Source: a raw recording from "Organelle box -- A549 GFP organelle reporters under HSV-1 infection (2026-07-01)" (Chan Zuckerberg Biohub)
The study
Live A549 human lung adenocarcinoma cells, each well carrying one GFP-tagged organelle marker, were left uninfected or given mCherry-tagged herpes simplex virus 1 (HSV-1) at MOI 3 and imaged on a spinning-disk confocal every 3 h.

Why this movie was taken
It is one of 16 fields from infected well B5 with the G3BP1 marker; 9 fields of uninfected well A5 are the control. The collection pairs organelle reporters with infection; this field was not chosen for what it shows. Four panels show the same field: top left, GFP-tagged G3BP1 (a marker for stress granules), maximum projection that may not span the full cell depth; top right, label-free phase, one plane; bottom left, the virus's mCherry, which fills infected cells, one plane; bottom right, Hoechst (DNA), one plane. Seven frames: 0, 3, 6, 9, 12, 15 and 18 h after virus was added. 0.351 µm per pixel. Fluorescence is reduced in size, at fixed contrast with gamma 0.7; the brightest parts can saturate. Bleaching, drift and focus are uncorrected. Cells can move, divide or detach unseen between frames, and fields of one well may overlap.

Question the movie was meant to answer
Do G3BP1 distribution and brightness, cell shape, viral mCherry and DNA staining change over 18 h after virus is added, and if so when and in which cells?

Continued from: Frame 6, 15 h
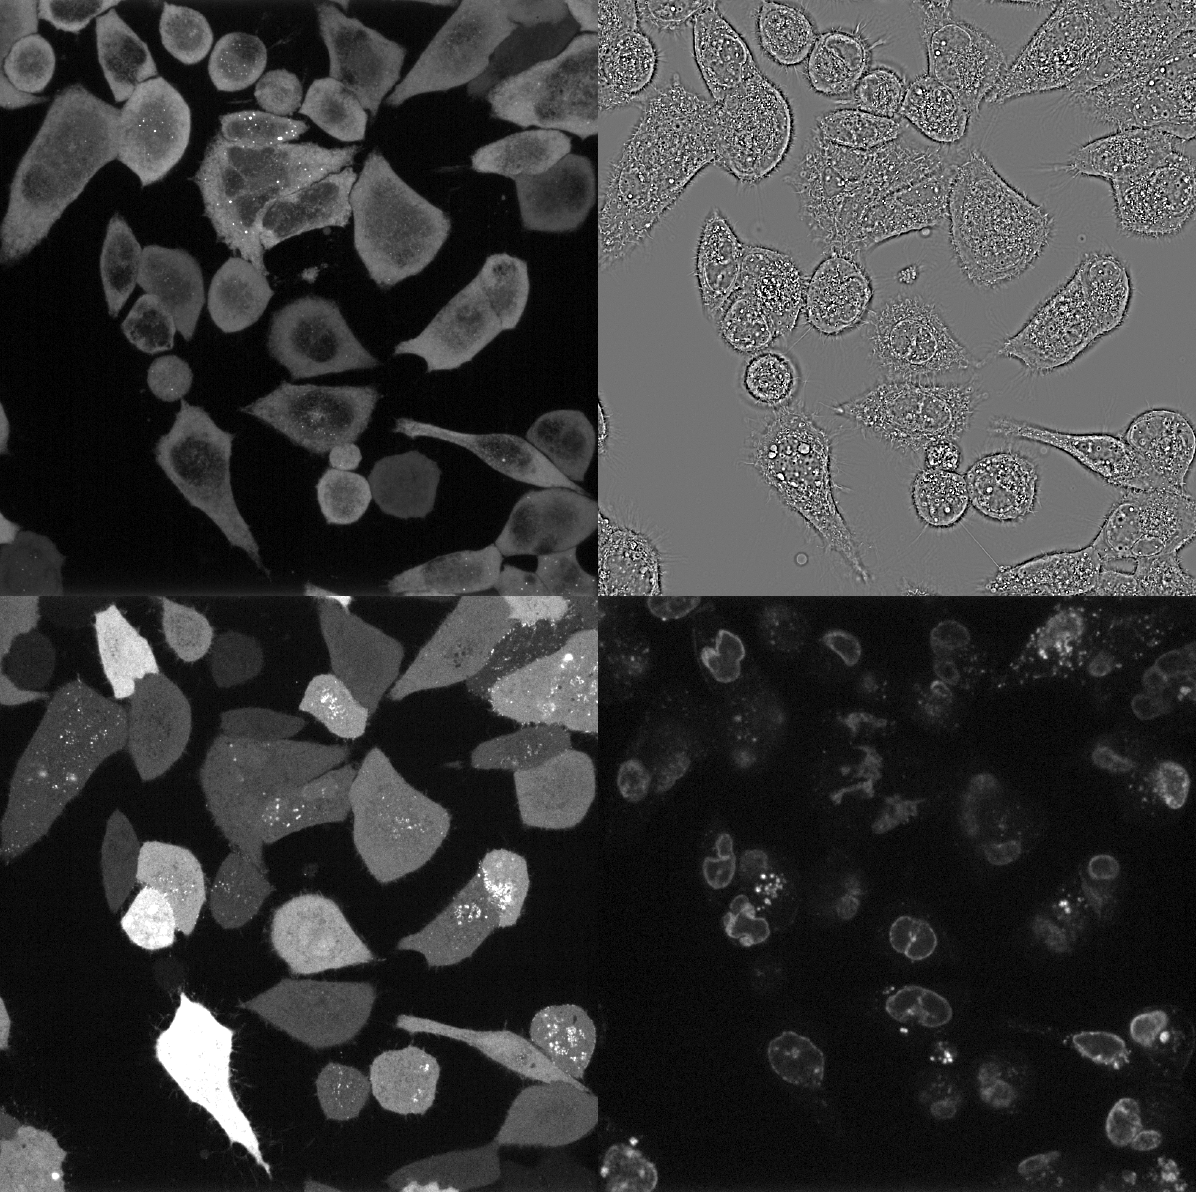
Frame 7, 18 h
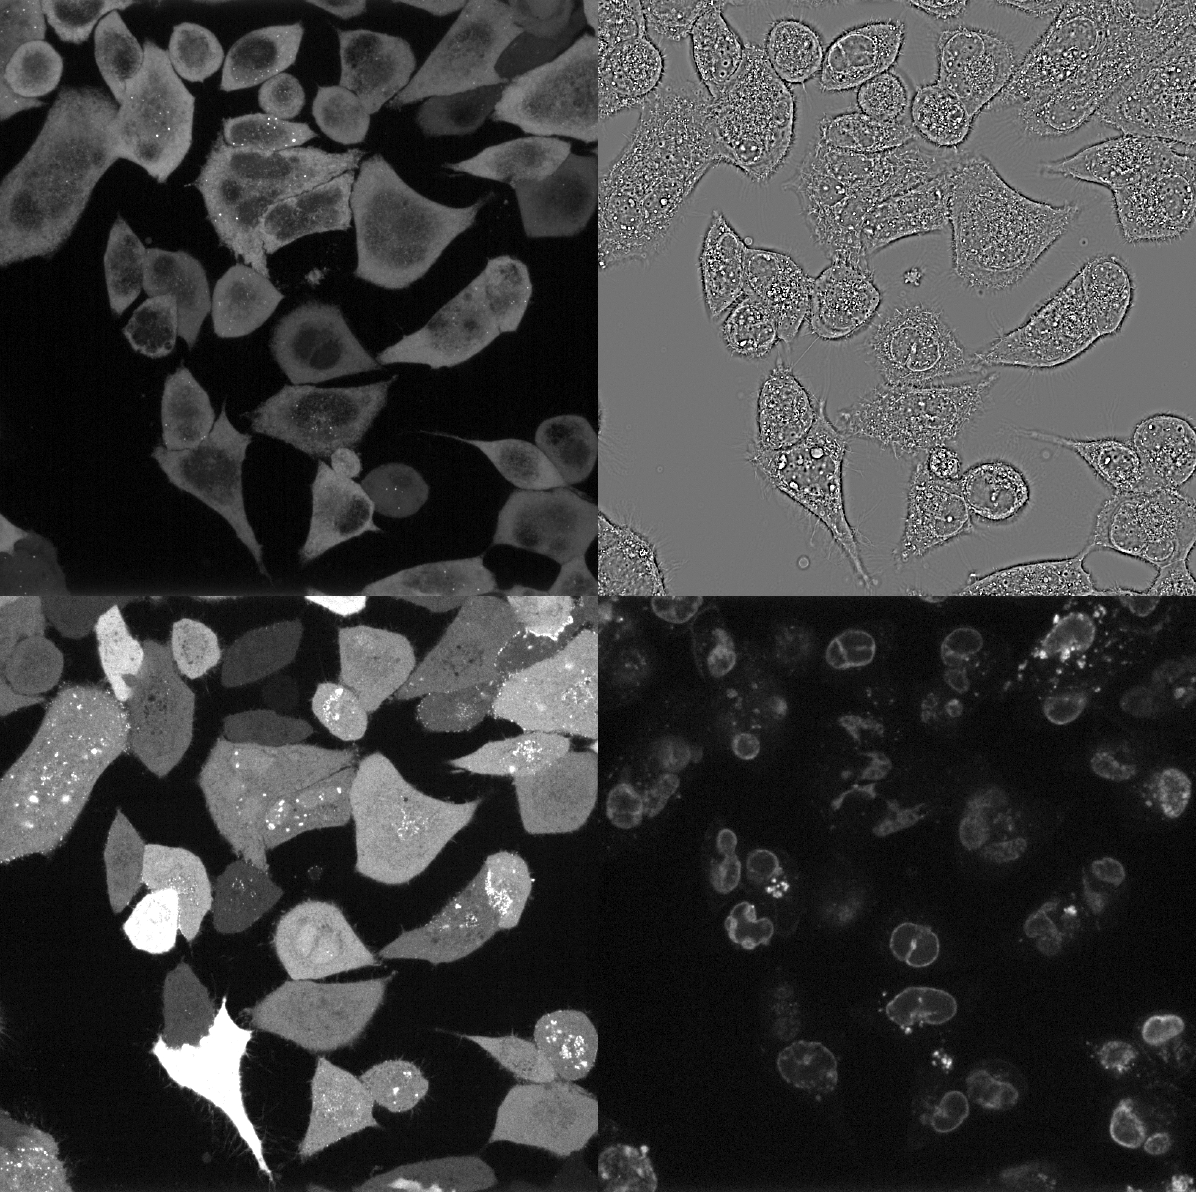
Infection now moves through late expression without widespread lysis: most cells stay attached while mCherry keeps rising, strongly in the broad left-edge body. The almost negative rounded cell has become weakly positive, so timing still differs between cells.

Several rounded cells regain adhesion. That late-expressing cell elongates against its saturated neighbour, and two others become spindle-shaped or polygonal. Rounding is therefore partly reversible, but respreading alone doesn't account for the left-edge body: three nuclei now lie in its continuous cytoplasm, matching the number of cells it replaced. Fusion is likelier there; in other work, HSV-1 glycoproteins that mediate entry also drive cell fusion (PMC5334651).

In one flat cell, a DNA septum still divides the nucleus into two lobes. Its cross-section has grown from about 220 to 240 µm² in 3 h. Both lobes keep G3BP1 at about 40% of its cytoplasmic level and contain mCherry slightly above the surrounding cytoplasm, consistent with large, coalesced replication compartments compressing host chromatin.

No general granule response develops. The capping cell keeps its G3BP1 puncta despite brighter mCherry and the broad central body keeps fewer, so reporter expression and granules can coexist. A rounded cell low in diffuse G3BP1 stays low with its nucleus in focus, weakening the focus explanation; host shutoff remains only a possibility.

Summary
HSV-1 takes over these A549 cells asynchronously, and most don't mount a sustained stress-granule response. G3BP1, which can condense with stalled mRNA, is mainly cytoplasmic and diffuse at 0 h. By 3 h, before mCherry is detectable, some cells have withdrawn their margins. By 6 h a minority express faint mCherry, while about six others, all at background mCherry, form probable stress granules. At 9 h nearly half contain mCherry, and many of their nuclei show a Hoechst rim around a dim interior, as expected if replication compartments displace chromatin. Several granular cells lose their granules as mCherry appears between 9 and 15 h. Other cells gain or keep puncta while mCherry rises, so any suppression is incomplete. In other work, HSV-1 ICP34.5, Us11 and vhs oppose eIF2α phosphorylation and wild-type strains accumulate few granules (PMC4810271); none of these proteins is measured here. By 15 h nearly all cells express mCherry. At 18 h most remain attached, several rounded cells have respread, and one broad body has probably formed by fusion.

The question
The movie answers much of this. Viral mCherry clearly changes: absent at 0 and 3 h, faint at 6 h, widespread by 12 h and nearly universal at 15 to 18 h. Cell cover stays near 68% to 3 h, falls to 52% at 6 h and 42% at 12 h, then recovers to 48%; in three uninfected fields it rises to about 90%, so retraction goes with infection. Hoechst shifts to nuclear rims in many positive cells from 9 h, without a comparable shift in the two control fields measured. G3BP1 forms granules in only a few cells per frame from 6 h, some transient, some persisting to 18 h; clusters like these are almost absent from the uninfected fields. Diffuse G3BP1 falls by about a third, against 1–13% in uninfected fields, so bleaching alone doesn't explain it. With one control well and unseen 3 h gaps, well differences and the cause in each cell remain open.

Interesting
1. A bilobed nucleus (6 and 9 h) becomes larger and rounder, from about 195 to 240 µm² by 18 h, with a DNA septum still present; another late nucleus has a similar septum. Replication compartments in each lobe may expand and squeeze chromatin between them. Moderately sure; image ICP8 and a lamin in 3D every few minutes, with and without a viral polymerase inhibitor.

2. Granules appear before detectable mCherry in about six cells, and several granular cells lose them as mCherry rises; the best-followed goes from about 20 to none between 6 and 15 h. This could be a sensing window closed by viral proteins, or spontaneous recovery. Moderate confidence in the sequence, low in the cause; stain for eIF2α-P, ICP4 and a second granule marker, then compare ICP34.5 or vhs mutants and PKR knockout cells.

3. mCherry accumulates in bright puncta, in some cells among cytoplasmic Hoechst puncta but not on them. Lysosomal or autophagic uptake of this acid-stable protein is possible, but the mismatch means the two labels mark different bodies. Low confidence; co-image LAMP1 and a capsid marker, and test bafilomycin and autophagy-deficient cells.

